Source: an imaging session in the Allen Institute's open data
# Inhibition in the visual cortex of a fidgeting novice

The mouse in this session hardly ran. It sat in front of a striped screen, early in learning to lick when the stripes turned, and every few seconds it shifted its body and tried the water spout. Nothing on the screen prompted these tries and no water followed them. Yet they recruited 96% of the inhibitory neurons recorded in its primary visual cortex, more than the turning of the stripes did. When the mouse earned water and licked steadily, the same network settled back to its resting level.

Vision was not lost in this commotion. Tuned cells went on signalling a motionless grating for at least 20 seconds without fading, and a try at the spout usually strengthened their signal. Other cells, slow ones that followed the animal's movements most closely, tended to be pushed down by a new grating. The inhibitory population thus carried both the state of the body and the content of the screen, and each altered how the other was expressed.

## The cells and the task

Inhibitory neurons release GABA and control when, and how strongly, their excitatory neighbours respond. Other work divides them into families. Parvalbumin (PV) cells inhibit cell bodies, somatostatin (SST) cells inhibit dendrites, VIP cells mainly inhibit other inhibitory cells, and neurogliaform cells spread slow inhibition through the top layers. In this five-month-old male, the calcium indicator jGCaMP8s was targeted to all inhibitory neurons. The families cannot be told apart here, so any family named below is a guess.

The recording followed 570 cell bodies for an hour, at 9.5 frames per second. They lay in eight planes 43 to 334 µm deep, from layer 1 to about the bottom of layer 2/3, in a column 400 µm wide. Activity is given as ΔF/F, the percentage by which a cell's fluorescence exceeds its baseline, and differences are given in percentage points.

The mouse sits head-fixed on a running wheel. In this early training stage a static grating stays on the screen and occasionally turns by 90 degrees. A lick within a second of that change earns water, and a premature lick postpones the next change. There were 255 changes, a median of 10 seconds apart. The mouse caught 94, missed 148 and was given free water on 13. No pupil or eye measurements were available.

## 1. Almost the whole network surges around an unprompted lick

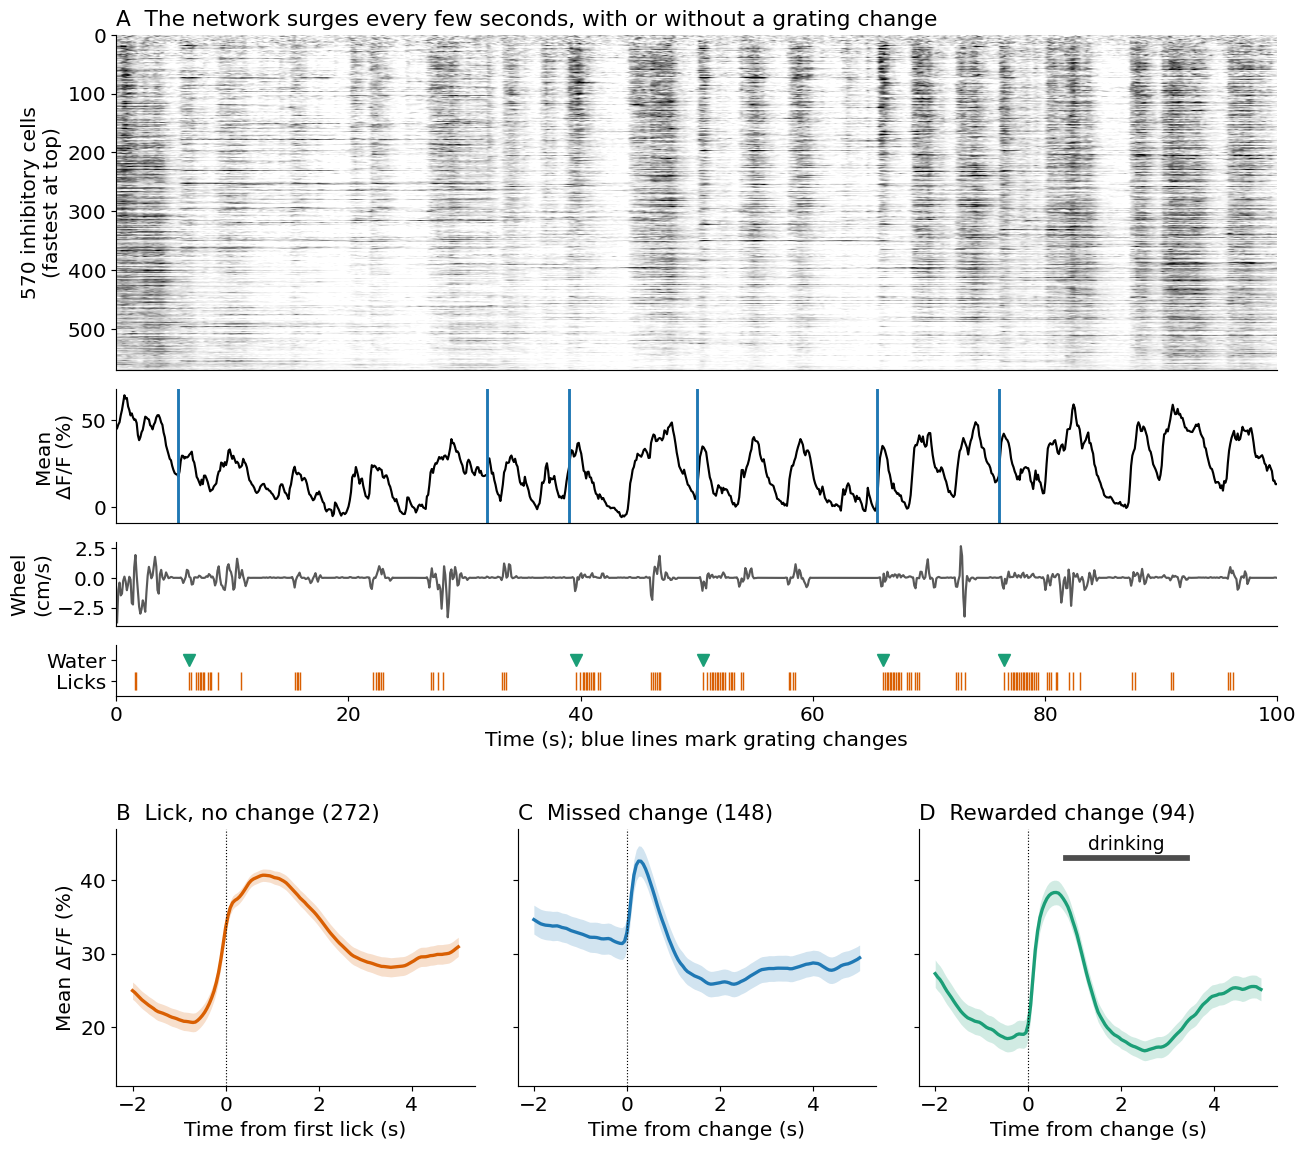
The inhibitory cells rose and fell together (panel A). One shared pattern accounted for 37% of their variance. The population produced 622 surges of at least 10 points, a median of 5 seconds apart but with no steady rhythm. Only 19% began at a grating change. Half came with licking and no change, and 31% came with neither.

The clearest cases were 272 brief lick bouts well away from any change or reward. Around these bouts 550 of the 570 cells increased their activity beyond chance and two decreased it. The population mean rose by 19 points and stayed above half its peak for about 2.5 seconds (panel B). Grating changes excited 455 cells (80%). A change that the mouse missed raised the mean by 11 points, for about half a second, although it started from a higher level and so reached a similar peak (panel C).

The surge began about 0.4 seconds before the tongue touched the spout and was more than half complete at contact, so it cannot be a reaction to finding the spout dry. Nor did it reflect the penalty for licking early, since penalised and unpenalised licks both brought 18 points. Movement of the brain should brighten some cells and dim others, which does not fit a count of 550 to two. The mesh of fibres around the cells surged about as strongly, which makes the count less certain for dim cells, but 94% of cells still rose after that surrounding signal was subtracted.

In the last ten minutes, when the mouse had nearly stopped licking, surges continued at 9 per minute, against 11 at mid-session. Surges with and without licks recruited cells in nearly the same proportions (correlation across cells 0.90). Missed changes recruited them quite differently (0.39). About four in ten surges with neither lick nor change came with a still wheel, and may reflect arousal or unmeasured movements.

One probable source is a broadcast signal that accompanies arousal and the start of movement. In other mice, axons carrying acetylcholine and noradrenaline to the cortex become sharply more active with even brief facial twitches (Collins and colleagues, 2023). Stimulating the source of the acetylcholine activates most VIP and layer 1 cells, but has mixed effects on PV cells and little on SST cells (Alitto and Dan, 2013). A surge of nearly every cell therefore probably also needs input from motor areas or local excitatory cells.

## 2. The cells follow the body more than the tongue or the water

If licking itself drove these cells, drinking should drive them hardest. It did not (panel D above). About two seconds after a reward the mouse was licking 4.3 times per second, yet mean activity was back at 17%, close to the 19% that preceded the change. Two seconds after an unrewarded try the mouse had nearly stopped licking, and activity was still 35%.

About half of this difference went with the rest of the body. A drinking mouse moved the wheel only slightly, whereas a mouse trying the spout usually rocked it. With wheel motion matched, the gap shrank to 17% against about 25%. The remainder may reflect drinking itself, or the dip that follows a grating change even without water (section 4). Larger movements during a try went with longer surges, but the initial rise was no bigger.

Over the hour, population activity averaged 16% during stillness, 46% during fidgeting and 67% during walking. Fidgeting, meaning wheel motion without sustained forward travel, filled 28% of the task. Walking filled only 79 seconds, at about 4.5 cm/s, but it raised the activity of 520 cells (91%) and lowered that of six. Wheel motion alone predicted 52% of the variance of the population mean in held-out data, and licking and reward alone 9%. Of the median cell's variance, 28% was explained only by movement, licking and reward, and 4.5% only by the screen. A screen that changed more often would presumably claim a larger share.

In other work, some inhibitory types, notably putative PV basket cells, are more active in quiet, synchronised states than during running (Bugeon and colleagues, 2022). Almost no cells preferred stillness here. One possible reason is that a grating was always present, and locomotion activates PV, SST and VIP cells alike during visual stimulation (Pakan and colleagues, 2016). Reward activates most VIP cells across the cortex (Szadai and colleagues, 2022), yet here a rewarded change brought a peak of 20 points, about the same as an empty try at the spout. Still, 16% of cells remained elevated during drinking, whether because of the water or the new grating.

## 3. Fast cells favour the screen, and slow cells favour walking

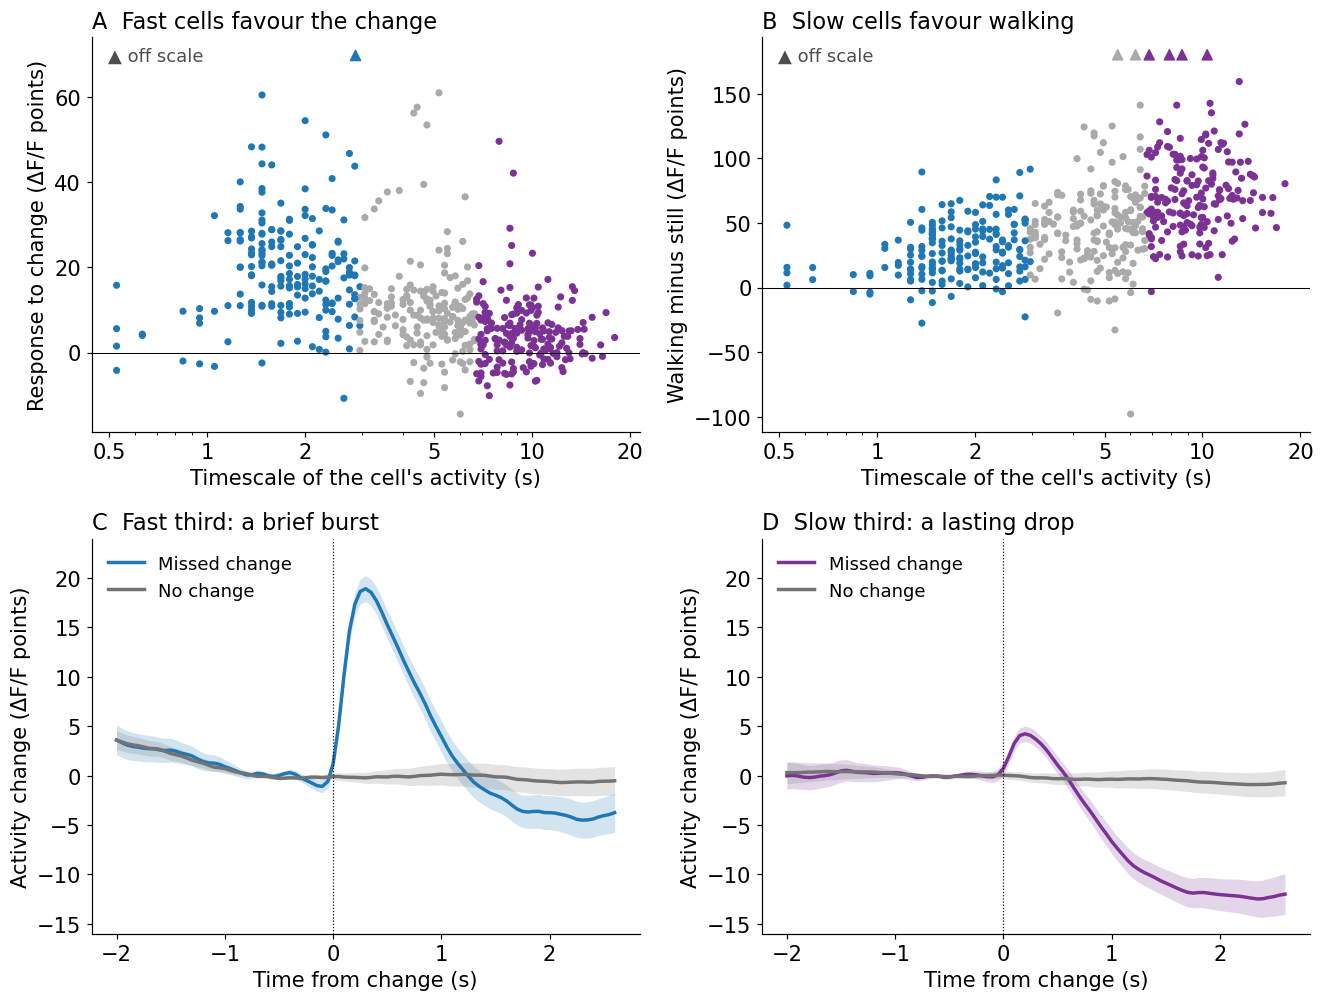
Although they surged together, the cells differed about tenfold in how long their activity lingered. This timescale, the delay over which a cell's activity loses most of its resemblance to itself, ran from 1.3 to 12 seconds across the central 90% of cells. It was a stable trait, with a rank correlation of 0.88 between the two halves of the session.

The fastest third of cells, with a median timescale of 1.8 seconds, answered a grating change with 20 points and walking with 29. The slowest third, at 9.3 seconds, answered a change with only 5 points and walking with 76 (panels A and B). The cells formed a continuum, and those more strongly driven by walking tended to be less driven by the change (rank correlation −0.38). A brief try at the spout raised fast and slow cells about equally, by 19 and 16 points.

The median response to a change was 7 points in the four planes down to 163 µm and 13 points at 244 µm and below. Of the 39 cells that a change immediately suppressed, 31 lay in those upper four planes. Slow cells made up 28–41% of every plane except the deepest, where they fell to 14%. In that deepest plane the screen explained more than behaviour did in 37% of cells, against 10% elsewhere.

A reasonable guess is that fast, deeper cells include PV cells fed by the visual input rising from layer 4, and SST cells driven by their excitatory neighbours. The slow ones may include VIP and neurogliaform cells governed by neuromodulators. A cell that follows prolonged movements will look slow for that reason alone. Slow cells also tended to be brighter, so the indicator may contribute, although the links to vision and walking survived allowing for brightness.

## 4. A new grating turns the slow cells down

After 114 missed changes with no lick in the next three seconds, fast cells gave a burst and then dipped slightly. Slow cells gave a small bump and then dropped (panels C and D above). At two seconds they were 11 points (standard error 1.5) below their course at comparable moments without a change, nearly a quarter of their preceding activity. The drop was reliable in 72% of slow cells and in 60% of all cells.

The change did not achieve this by making the mouse freeze. Slow cells fell by 12 points when the wheel was still throughout and by 10 points when it kept moving. The drop also depended on how active a cell already was. Nearly silent cells lost at most 2.5% of their fluorescence and highly active cells about 10%. Shadowing by dilating blood vessels should dim both by a similar fraction, so it can explain only a small part.

Two brief blank periods give mixed evidence. When the grating disappeared at the end of the task, slow cells climbed by about 50 points within six seconds, before the wheel began to move. That happened only once and could reflect arousal. Before the task, when the mouse walked in front of the blank screen, they were no more active than during walking with a grating.

High-contrast gratings are known to suppress many VIP cells while driving SST cells (Millman and colleagues, 2020), and Sncg cells, a rarer inhibitory family, are almost uniformly suppressed by visual stimuli (Bugeon and colleagues, 2022). A plausible mechanism is therefore that visually driven inhibitory cells inhibit the movement-driven ones. The order of events fits that account, but no connection was measured, and a loss of excitation could look the same.

## 5. A motionless grating stays in the network

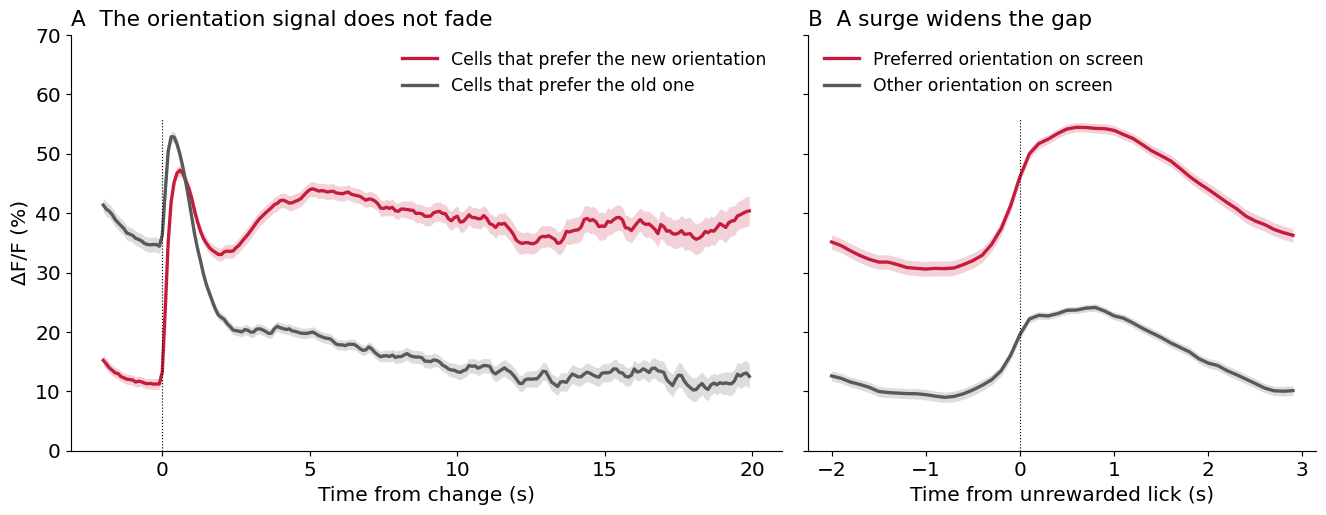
The burst after a change was broadly tuned. Only 20% of the excited cells responded at least twice as strongly to one orientation as to the other. What followed was more specific and durable. About five seconds after the change, 221 cells (39%) were reliably more active under one orientation, against 25% during the burst.

Panel A follows about 50 of the most strongly tuned cells, chosen on separate presentations. At a change, even the cells that had just lost their preferred orientation gave a burst. Cells preferring the new orientation overtook them after 0.8 seconds, a delay that includes the decay of the calcium signal. In the 46 presentations that lasted more than 20 seconds, the gap was 25 points at about six seconds and 27 points at 18–20 seconds. At that late time the population still identified the orientation on 98% of held-out presentations.

The cells distinguished more than orientation. Each orientation came in two versions, rotated by 180 degrees, which for a static grating should differ only in where the light and dark stripes fall. For one orientation, 41% of cells told the versions apart and the population identified them without error. For the other, 14% of cells did so and the population was 84% correct. Neighbouring cells were no more alike in these preferences than distant ones.

Inhibitory cells, especially PV cells, are often described as pooling their neighbours indiscriminately. Many cells here probably draw instead on inputs biased toward a particular orientation and stripe position. Their sensitivity to position also suggests that the eyes kept roughly the same direction of gaze. Why the signal did not adapt is unknown. Small eye movements may refresh the image. Repeated surges may help, but the gap was still about 20 points after five seconds of stillness.

## 6. Surges strengthen the signal of the grating

A surge might simply add the same amount to a cell whatever the screen showed. It did more than that (panel B above). With their preferred orientation on the screen, tuned cells rose from 31% to 54% around an unprompted lick. With the other orientation on the screen, they rose from 10% to 23%. The difference between the two orientations grew by 9 points (95% interval 7 to 11), or about 40%, and widened in three quarters of bouts. Surges without licks widened it by about 4 points.

Across the population, a cell's standing preference for an orientation predicted, on separate presentations, which orientation would give it the larger surge (correlation 0.53). The same held for the better-distinguished pair of stripe positions (about 0.7).

This resembles the known increase in visual gain during running, delivered here in pulses of about two seconds in a mouse that was going nowhere. A shared excitatory push could produce it, because cells already held near threshold by their preferred grating would gain the most spikes.

Alternatively, the indicator may brighten disproportionately in cells that are already active. Also, head-fixed mice move their eyes when they attempt head movements (Zahler and colleagues, 2021), so a fidget may jog the stripes across the retina. A large eye movement should scramble the preference for stripe position, which the surges instead reinforced, but a small one cannot be excluded.

## 7. High inhibitory activity forecasts a miss, but so does the wheel

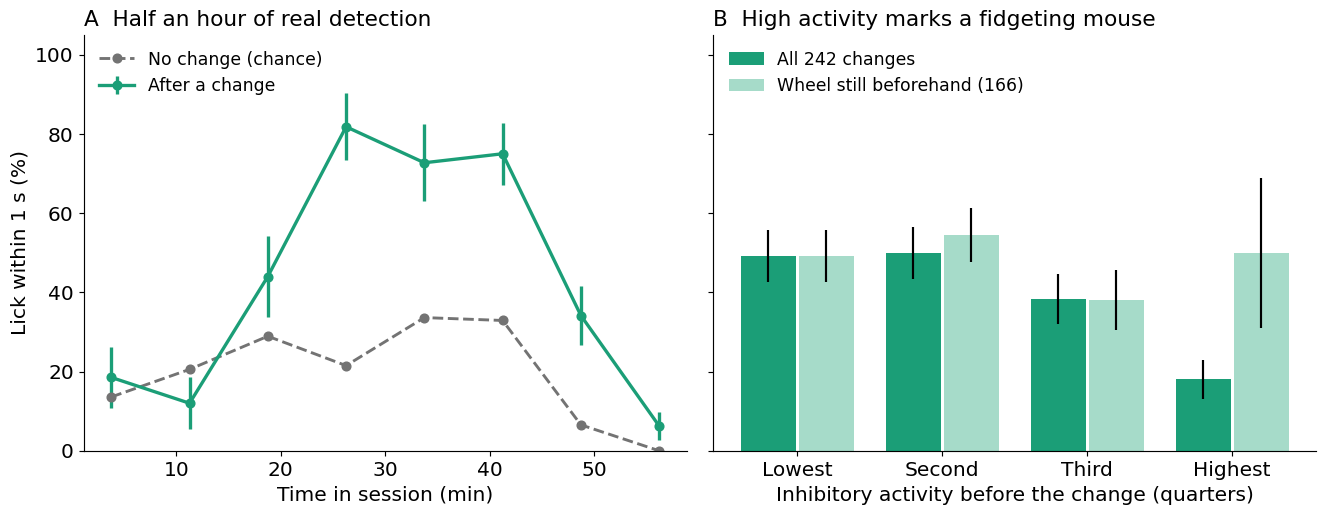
The mouse passed through three phases (panel A). For the first 15 minutes it caught 15% of changes, no better than the 18% expected from its unprompted licking. Over the next half hour it caught 68%, against a chance level of 29%. In the last 15 minutes it largely stopped licking and caught 19%, still above a chance level of 3%. Successful licks came a median of 0.59 seconds after the change.

The inhibitory cells' response to the change varied far less than this, averaging 9.9, 13.0 and 10.5 points in the three phases. The change was reaching visual cortex all along. What came and went was probably the animal's use of it, through learning or motivation, which one session cannot separate. The early response was larger on hits than on misses (13 against 9 points), possibly because the lick surge had begun.

The state of the network just before a change predicted the outcome. Activity averaged 19% before hits and 32% before misses, a gap larger than slow drift across the session could explain. The mouse caught about half of the changes that arrived when activity was below its median, and 18% of those in the highest quarter (panel B).

Strong inhibition might hide the change from the mouse, but this session cannot separate inhibition from movement. Of the 61 changes in the highest quarter, 53 arrived while the wheel was moving. The mouse caught half of the other eight, too few to settle the matter. Whether activity improved a forecast based on the mouse's behaviour depended on how recent movement was counted. These cells reported a restless state in which the mouse tended to miss, and nothing here shows that they caused the misses.

## What this adds up to

In this one mouse, inhibitory activity in the upper layers of visual cortex largely tracked small, self-generated movements, most of which a simple division into running and resting would have counted as rest. A grating change briefly excited most cells and then lowered the slow, movement-linked ones. Tuned cells kept signalling the grating while it stayed on the screen, and surges enlarged that signal.

Excitatory cells were not recorded, so a surge need not mean that the cortex was being silenced. Inhibition may have been rising to match excitation. One guess worth testing is that training will thin out these surges as the mouse learns to wait quietly. If so, part of any apparent change in inhibition with learning would really be a change in how the animal sits.

